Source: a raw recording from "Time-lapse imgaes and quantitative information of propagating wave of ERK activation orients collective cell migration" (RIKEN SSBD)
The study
The collection was made to study how activity of the kinase ERK relates to collective cell migration. Other recordings cover a circular micropattern, myosin light chain co-imaging, an ADAM10 (metalloprotease) inhibitor and light-driven ERK activation.

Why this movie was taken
It is the vehicle (DMSO) control for the ADAM10 inhibitor movie; dose and time of addition are unknown. Live cells expressing EKAREV-NLS, a nuclear FRET biosensor of ERK activity, form a sheet with cell-free gaps, imaged by epifluorescence. Colour is the biosensor ratio (inferred FRET/CFP): blue low (0.68 or less), through cyan, green and yellow, to red high (1.34 or more), on the same fixed scale as the inhibitor movie. Single panel, 64 frames, 2 min apart (archive-listed), 0 to 126 min, 0.87 µm per pixel. Background is masked, so black is both cytoplasm and cell-free surface; touching nuclei can merge, debris can pass the mask and outlines can flicker. The whole field jumps a few pixels over the first three frames, an uncorrected imaging shift.
Question the movie was meant to answer (inferred): without the inhibitor, how does nuclear ERK activity vary between cells and over time, and how do the cells move?

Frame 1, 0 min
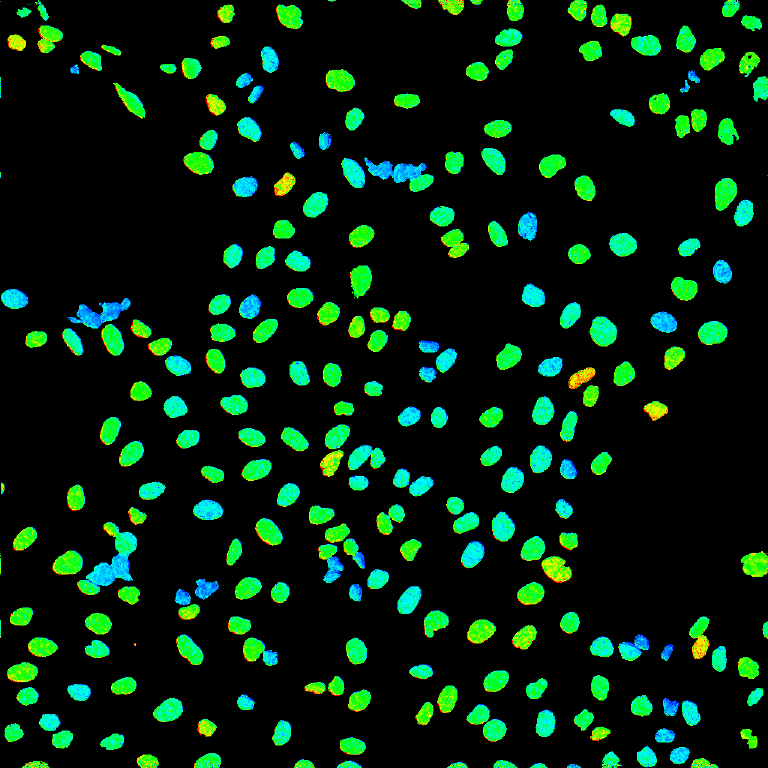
These MDCK cells form an epithelial sheet whose neighbours are mechanically joined, so they tend to move together and can spread into open space. EKAREV-NLS reports ERK in each nucleus: when ERK phosphorylates the sensor's substrate, the sensor folds and FRET rises, so a higher ratio means more kinase activity relative to opposing phosphatases. In other MDCK work, ERK activates ADAM17, which sheds EGF-family ligands that switch on EGFR and the Ras-Raf-MEK-ERK cascade in nearby cells (PMC9573968); ADAM10 also sheds ErbB-receptor ligands in other cells (PMC4196152). Pulling between cells can also trigger this relay, and ERK waves can then guide migration (PMC9573968). This vehicle control shows the behaviour expected with ADAM10 uninhibited.

At this moment the sheet has moderate, uneven ERK activity. Most nuclei have intermediate ratios, but neighbours often differ, so cells sharing the same medium are not in the same signalling state. A few are strongly active, some bordering the large gaps and others deep in the sheet, with no clear band of activity. Small, closely paired low-ratio bodies are probably newly divided daughters. The ragged low-ratio clumps could be cells completing division, with sensor still partly dispersed, or dying cells; one frame cannot tell, so I would not read either as ordinary quiet nuclei. Nor can it show whether activity is pulsing, spreading or steady, or which way cells are moving.

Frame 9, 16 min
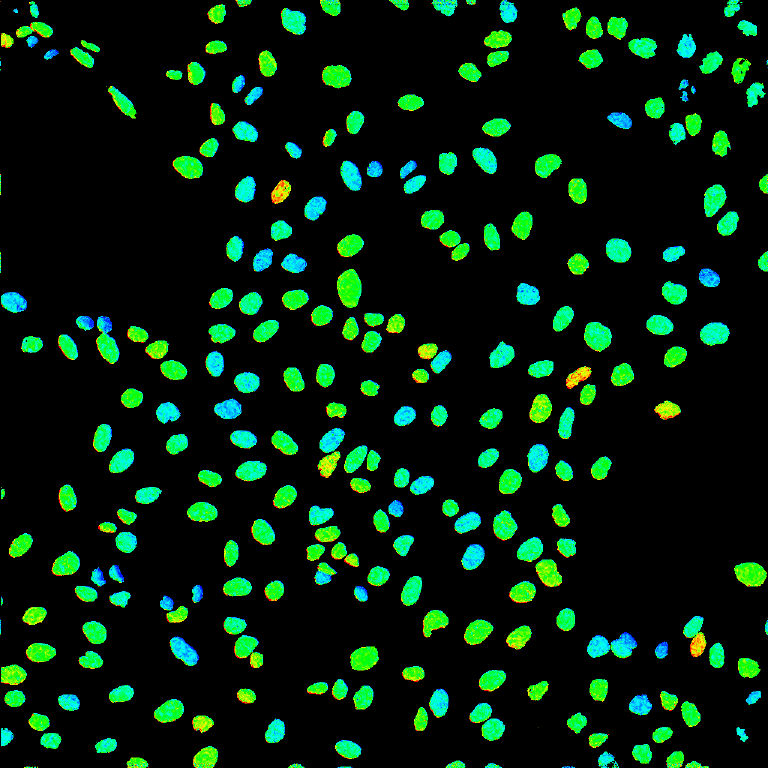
Several cells are finishing division. Four low-ratio clumps resolve into pairs of compact bodies, as expected when sensor dispersed by nuclear envelope breakdown is re-imported into daughter nuclei. The ratio stays low in these new pairs, but in the sheet interior one pair that was already separate at 0 min climbs to above-intermediate by 16 min. ERK signalling therefore probably recovers soon after mitotic exit, although phosphatases could contribute to the early low.

One interior cell is probably entering mitosis. Its sensor abruptly spreads into a tailed shape by 2 min, nearly doubling the labelled area, as expected when the nuclear envelope breaks down and sensor floods the cytoplasm. The cell then rounds up, drawing the label into one large oval by 14 to 16 min, still bigger than before and at a steady intermediate ratio. It has formed no daughters yet, so an envelope rupture without division is not excluded.

Elsewhere, non-dividing cells change independently: some quiet nuclei activate while others dim, and a few strongly active ones persist. No coherent ERK wave or clear collective flow is evident yet.

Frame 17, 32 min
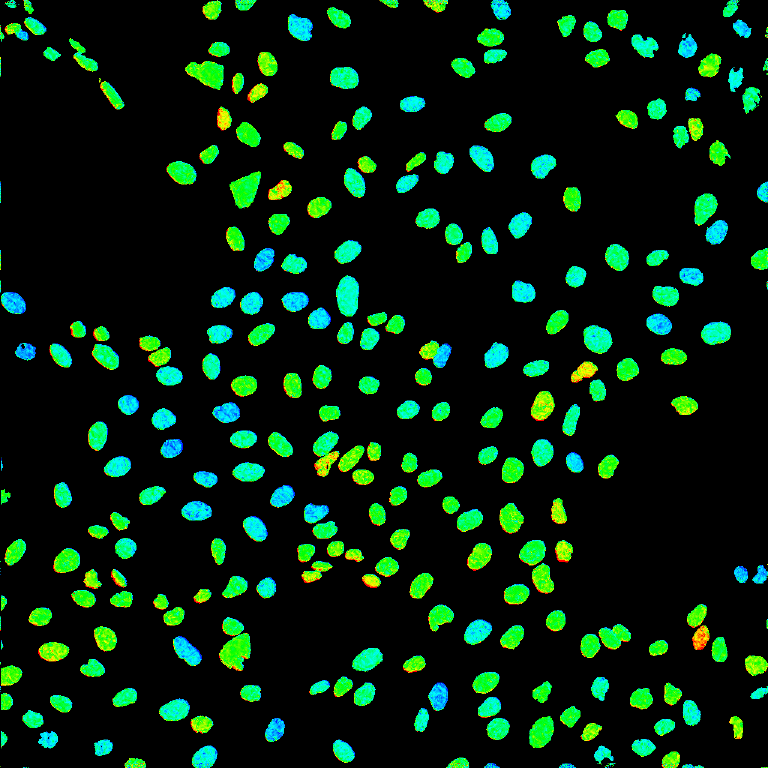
Daughter cells are rapidly regaining ERK activity after division. At least five low-ratio pairs reach intermediate or higher ratios, and in the lower interior one pair is still low at 26 min but strongly up by 30 min. This firms up post-mitotic recovery. At the right gap a cell with broadly dispersed sensor dims over 20 to 22 min while still undivided, then splits into two low-ratio daughters by 26 min, so the fall starts before daughter nuclei re-form. EKAREV's substrate peptide can be phosphorylated by CDK1 as well as ERK (PMC12702685), so loss of CDK1 activity around anaphase may contribute, as may mitotic phosphatases. The large interior oval also dims from 28 to 32 min, which suggests it is approaching division.

Three other cells now fill with sensor, giving polygonal outlines, probably from nuclear envelope breakdown at mitotic entry; they have no daughters yet. At the upper right, a group of small low-ratio bodies draws together into one small nucleus by 30 min, so such fragments are not simply debris.

Non-dividing cells no longer look wholly independent: a left-interior neighbourhood dims while cells nearer the centre and lower right rise. Shared ligand or mechanical cues could do this, but no travelling front is clear. One isolated gap cell advances roughly 15 µm, without evident collective flow.

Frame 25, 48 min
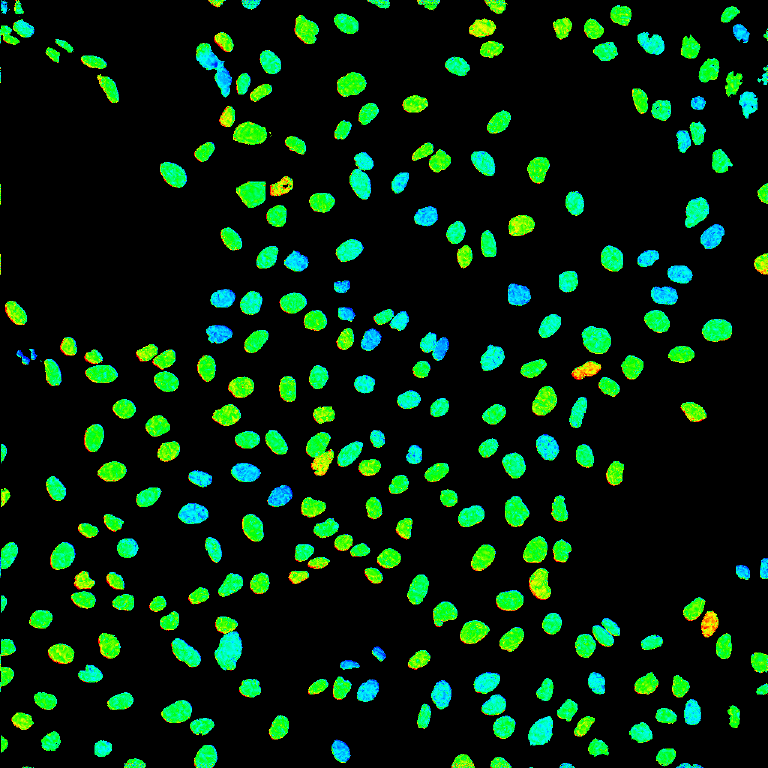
A patch of left-interior cells is switching ERK back on neighbour by neighbour, a hint of local relay. One quiet cell on its lower-left side rises by 38 min, an upper-right one by 40, and the cells between follow at 42 to 48. Cells to the lower right of the core also recover, but several core nuclei stay low, so activation seems to close in from several sides rather than sweep as one front. Some active central neighbours meanwhile dim, suggesting pulses. Shed EGFR ligand or pulling could couple these cells, or they may share similar timing.

Two cells divide by 38 min. One is the large interior oval: after dimming, it separates into two low daughters by 36 to 38 min, about 34 min after its sensor spread, so that spread was nuclear envelope breakdown at mitotic entry. An upper-left polygonal cell becomes a low pair by 46, and another cell there has newly filled with sensor. A lower-left polygonal cell dims by 48 while still undivided, again placing the fall ahead of daughter nuclei, fitting CDK1 loss or phosphatase action around anaphase.

A low-ratio cell bordering the left gap, dimming and shrinking since about 20 min, breaks into several bodies by 46 min. Apoptosis could do this, but so could a nucleus breaking into lobes or micronuclei.

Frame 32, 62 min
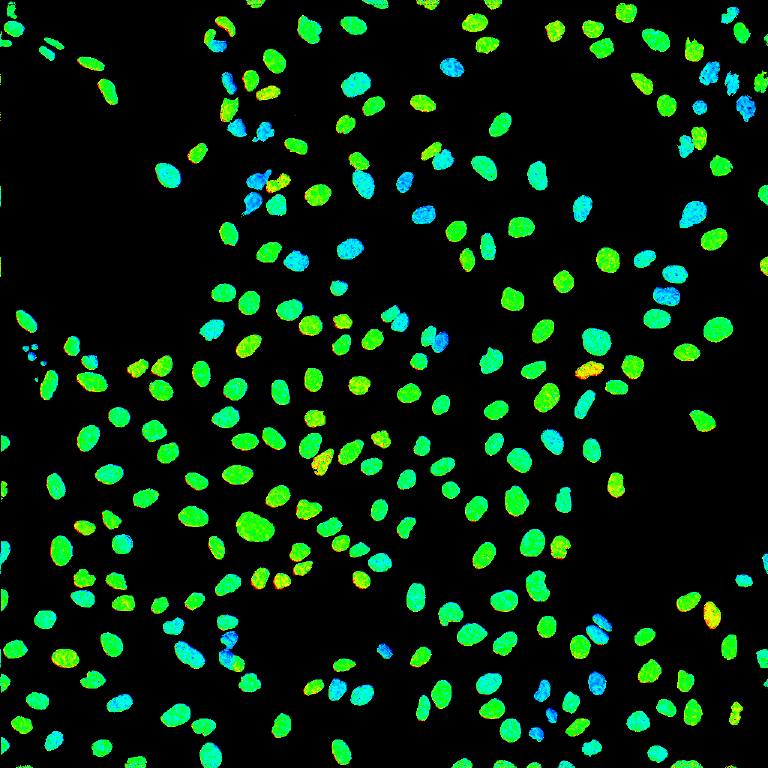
ERK activation now completes its spread through the left-interior patch: most core nuclei that were still low at 48 min recover by 56 to 60. Order is clearest toward the centre, where one core cell rises by 52 min and its neighbours to the right follow at about 54 and then 60. At the core's lower right the order reverses: one cell rises by 52 and its inner neighbour by 56. Some cells to the left, active at 48, meanwhile dim. This fits local relay of pulses entering from more than one side, by shed EGFR ligand or pulling, though several core cells switch on together, so shared timing remains possible. Left-interior nuclei drift only a few µm leftward, too little to link to signalling.

Both large upper-left cells dim by 58 min and are low pairs by 60, again placing the ratio fall before daughter nuclei separate. Two lower cells divide too. A left-interior nucleus abruptly enlarges between 50 and 52 min, probably envelope breakdown at mitotic entry. The fragmented cell beside the left gap scatters into four or five small bodies that persist without further shrinking, which leaves apoptosis or a broken-up nucleus both open.

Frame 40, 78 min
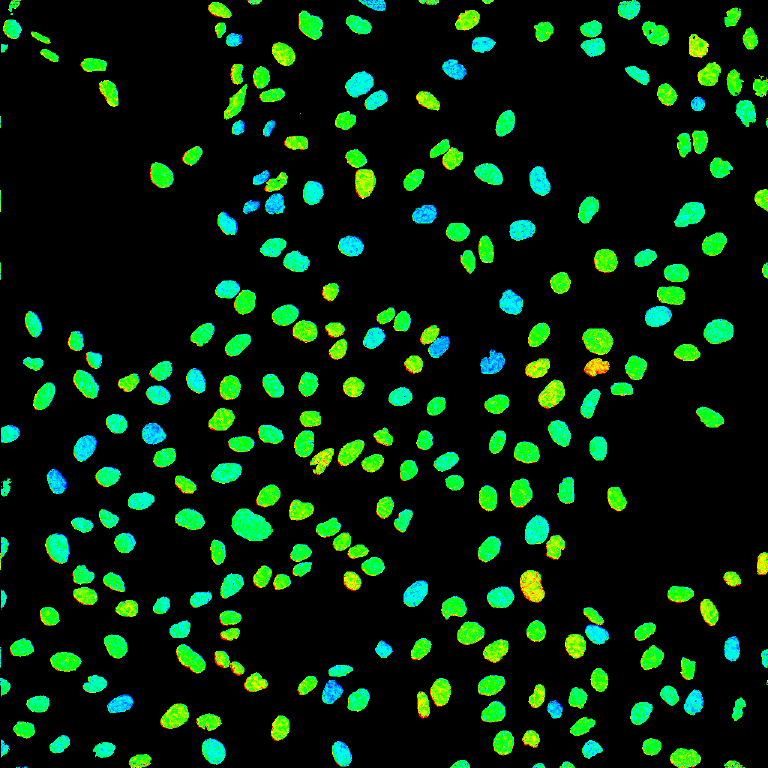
The left-interior ERK pulse is ending, mostly from its left side: several recovered nuclei there fall to low ratios, one by 68 min and others by 72 to 78. Two cells just to their right turn active again by 78, one after dipping around 68, so signalling is pulsatile rather than a lasting switch. Around the persistently strong cell at the right, neighbours rise while two cells farther left dim. Shed ligand or pulling could explain such a local cluster, but a lower-right cell surges over 64 to 70 min without its neighbours, so some activation looks cell-autonomous.

Daughters keep recovering, sometimes abruptly: a lower-left one jumps between 72 and 76 min. Probable sisters can recover unequally, so each cell probably sets its own timing.

The enlarged left-interior cell dims by 76 to 78 min while still undivided, again placing the ratio fall before splitting. The fragmented cell beside the left gap does not disappear: its bodies draw together from 66 min into a single nucleus by 78, and its ratio returns to intermediate. That makes apoptosis unlikely; a temporarily lobed or micronucleated nucleus is my best guess.

Left-interior nuclei drift only about 2 µm left on average, up to about 7, opposite to the earlier rightward trend, as in other MDCK work, but this is only suggestive.

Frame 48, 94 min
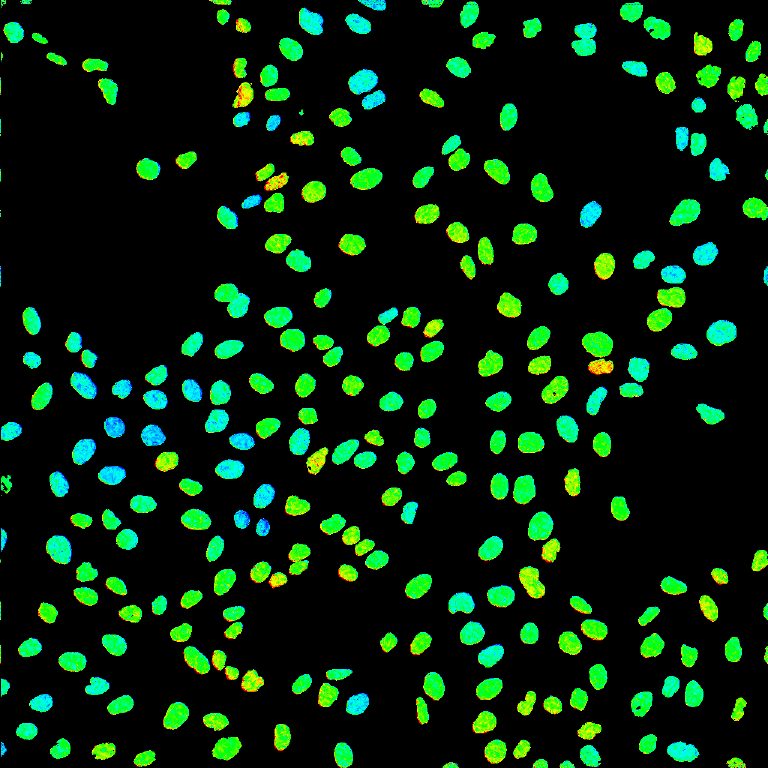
The left-interior ERK pulse is now shutting off with a rightward trend, as its activation partly did. Low activity already present at the far left extends through more neighbours: one cell just right of that group falls by 86 to 88 min, another below it by 92, and two nearer the centre dim last, by 92 to 94. This fits a loosely travelling pulse, with each cell switching on, then off, probably through negative feedback and phosphatases. One cell amid the quiet patch dims by about 80 to 88 min, then abruptly turns active again by 90 to 92 while its neighbours stay low, so single cells can also re-fire on their own.

Quiet upper-central cells meanwhile activate; three recover roughly left to right between 84 and 92 min, but others rise in parallel. Several upper-right cells dim.

The enlarged left-interior cell divides by 84 min, and its low daughters compact by 92, confirming mitosis.

Upper left-interior nuclei drift about 3 µm further left, a few up to 8, against the pulse, while some right-interior nuclei shift rightward. Migration guidance by ERK is plausible, but this correlation cannot separate it from spreading toward gaps.

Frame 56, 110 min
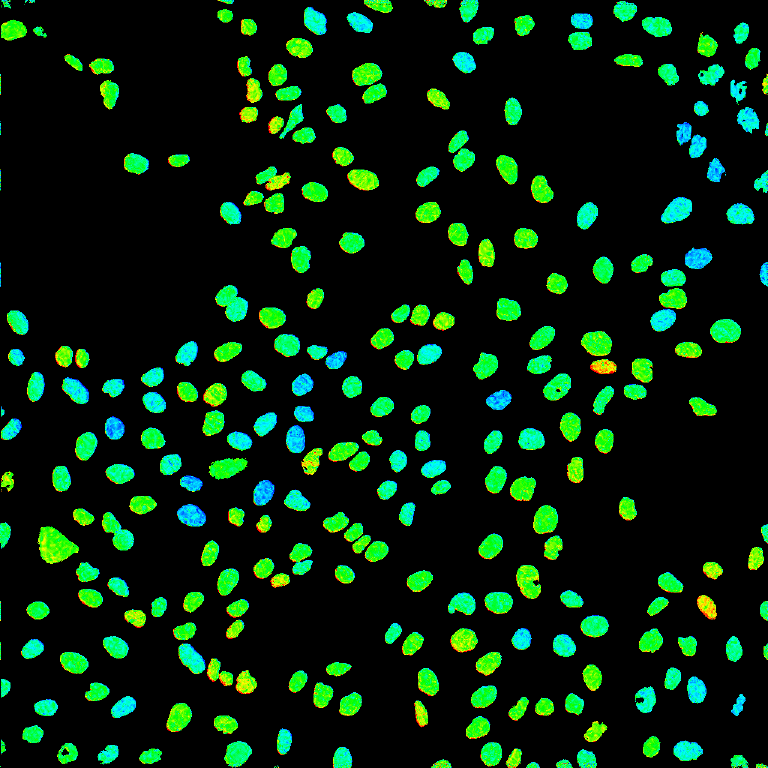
The left-interior cells are firing again while the previous ERK pulse is still leaving. One cell on the patch's central side activates by 100 min; a neighbour below it follows by about 102 to 104, and two just above, low at 100, by 108. Another cell farther left rises around 104. This resembles local relay from a new focus, by ligand or pulling, although spontaneous timing could contribute. Meanwhile, the shutdown reaches cells lower in the patch and toward the centre, and the lone re-fired cell amid the quiet patch dims. Several upper-right cells fall further.

A large lower-left cell rises in ratio by 100 to 102 min, then abruptly fills a polygonal outline by 108. Its nuclear envelope has probably broken down at mitotic entry; the preceding rise could be ERK or CDK1 acting on the sensor.

The daughters born by 84 min recover unequally, one by 102 and its sister by 110, each rising within about 4 min. A third of far-left nuclei, mainly beside the left gap, drift about 5 to 10 µm left, but the rest and the core nuclei barely move, so pulses and movement are not tightly matched.

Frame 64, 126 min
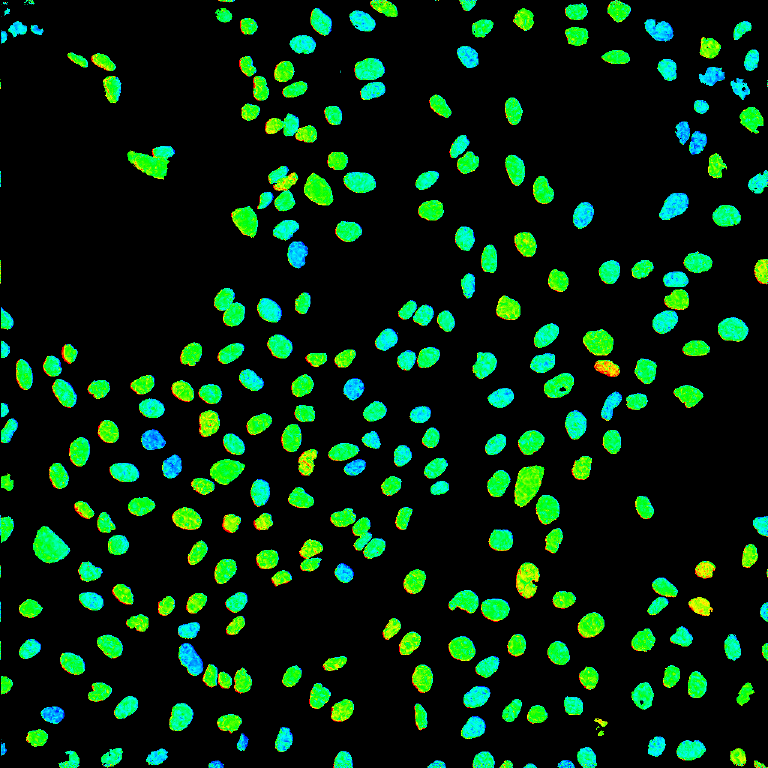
The left-interior patch is completing its next ERK pulse, again with a rightward trend. One core cell activates by 116 min, another to its right by 118, and others farther toward the centre by 124. Upper-left cells of the patch rise in parallel, by about 112 to 116, so relay and parallel firing coexist. One cell dims at 116 to 120, then is strongly active by 126, so its pathway can re-fire within minutes. Nuclei nearer the centre dim as the earlier shutdown travels on, while several quiet upper-right cells recover.

Four more cells abruptly fill with sensor, probably from envelope breakdown at mitotic entry. In two, one at the gap margin and one isolated, the ratio climbs gradually from low to intermediate over the 6 to 8 min before the sensor spreads and barely changes as it does. The rise therefore precedes envelope breakdown, as rising CDK1 or ERK activity in late G2 would produce, and is not caused by mixing with the cytoplasm. The lower-left polygonal cell dims but remains undivided.

A few nuclei beside the left gap shift at least 10 µm left while core nuclei barely move. Without inhibitor, then, activity recurs in local, partly relayed pulses; their causal link to migration remains unproven here.

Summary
MDCK cells in this sheet stay joined while each runs its own ERK cycle, partly coupled to its neighbours, probably by shed EGFR ligand or by pulling. At 0 min activity was moderate and uneven. A left-interior neighbourhood went quiet by 32 min. It recovered cell by cell from 38 to 60 min, closing in from several sides. It shut off over 68 to 94 min, later toward the right, then re-fired from about 100 to 126 min. Taken with the neighbouring centre, all three sequences tend to run rightward, but the scatter between cells is large, so this is at most a loose travelling pulse, probably ended by negative feedback and phosphatases. Elsewhere cells fired singly or in small clusters, and a few stayed strongly active throughout.

Cells kept dividing: sensor filled the cell when the nuclear envelope broke down, the ratio held at an intermediate level for roughly 20 to 30 min, fell before the daughters separated, and the daughters then recovered, often abruptly and not together. Two nuclei seen as low-ratio fragments gathered back into single nuclei. Several margin cells moved into the gaps, while many interior cells drifted only slightly.

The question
The movie answers this partly. Variation in ERK activity is clear: every frame shows neighbours at different ratios, and the left interior is low at 32 min, active at 62, low at 94 and largely active at 126, while the field average barely changes. Cells less than 40 µm apart fluctuate more alike than chance (correlation about 0.2), fading by roughly 90 µm, so coupling is local and weak. Relay is suggestive, since stepwise firing coexists with simultaneous and solitary firing.

Movement is modest and mixed. Left-interior nuclei drift left by about 2 to 3 µm per 16 min, some right-interior nuclei drift right, and cells at the upper-left and right gaps advance. One isolated right-gap cell advances until about 94 min, then turns back by 126. Leftward drift opposing rightward pulses fits ERK guidance seen in other MDCK work (PMC9573968), but gap-directed spreading explains it equally well. In the inhibitor movie the typical nuclear ratio starts the same, falls well below this control by 28 to 42 min and largely recovers by 70; with one movie each, that is a pointer, not proof.

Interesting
1. Mitotic cells all reach a similar intermediate ratio, by a gradual rise before envelope breakdown in those that started low, hold it, and lose it about 4 to 6 min before daughters separate. The sensor's substrate can be phosphorylated by CDK1 as well as ERK (PMC12702685), so mitotic readings may not report ERK. I am confident of the pattern, less of the cause. Test with a phospho-dead sensor, and with CDK1 or MEK inhibitors in mitotic cells.

2. One right-interior cell stays strongly active from 0 to 126 min while its neighbours fluctuate. It could have weak feedback, autocrine ligand or stress, or be a poor sensor expresser. The persistence is clear; the cause is a guess. Test with acute MEK or EGFR inhibition, and follow its fate.

3. A cell beside the left gap dims, breaks into small low-ratio bodies by 46 min, and gathers them into one nucleus by 78 min as its ratio recovers; an upper-right cell's fragments do the same by 30 min. Apoptosis would not be expected to reverse this way. A lobed or micronucleated nucleus is my guess, with confidence low because masking may hide dim parts. Test with a chromatin and a lamina marker, and a caspase reporter.

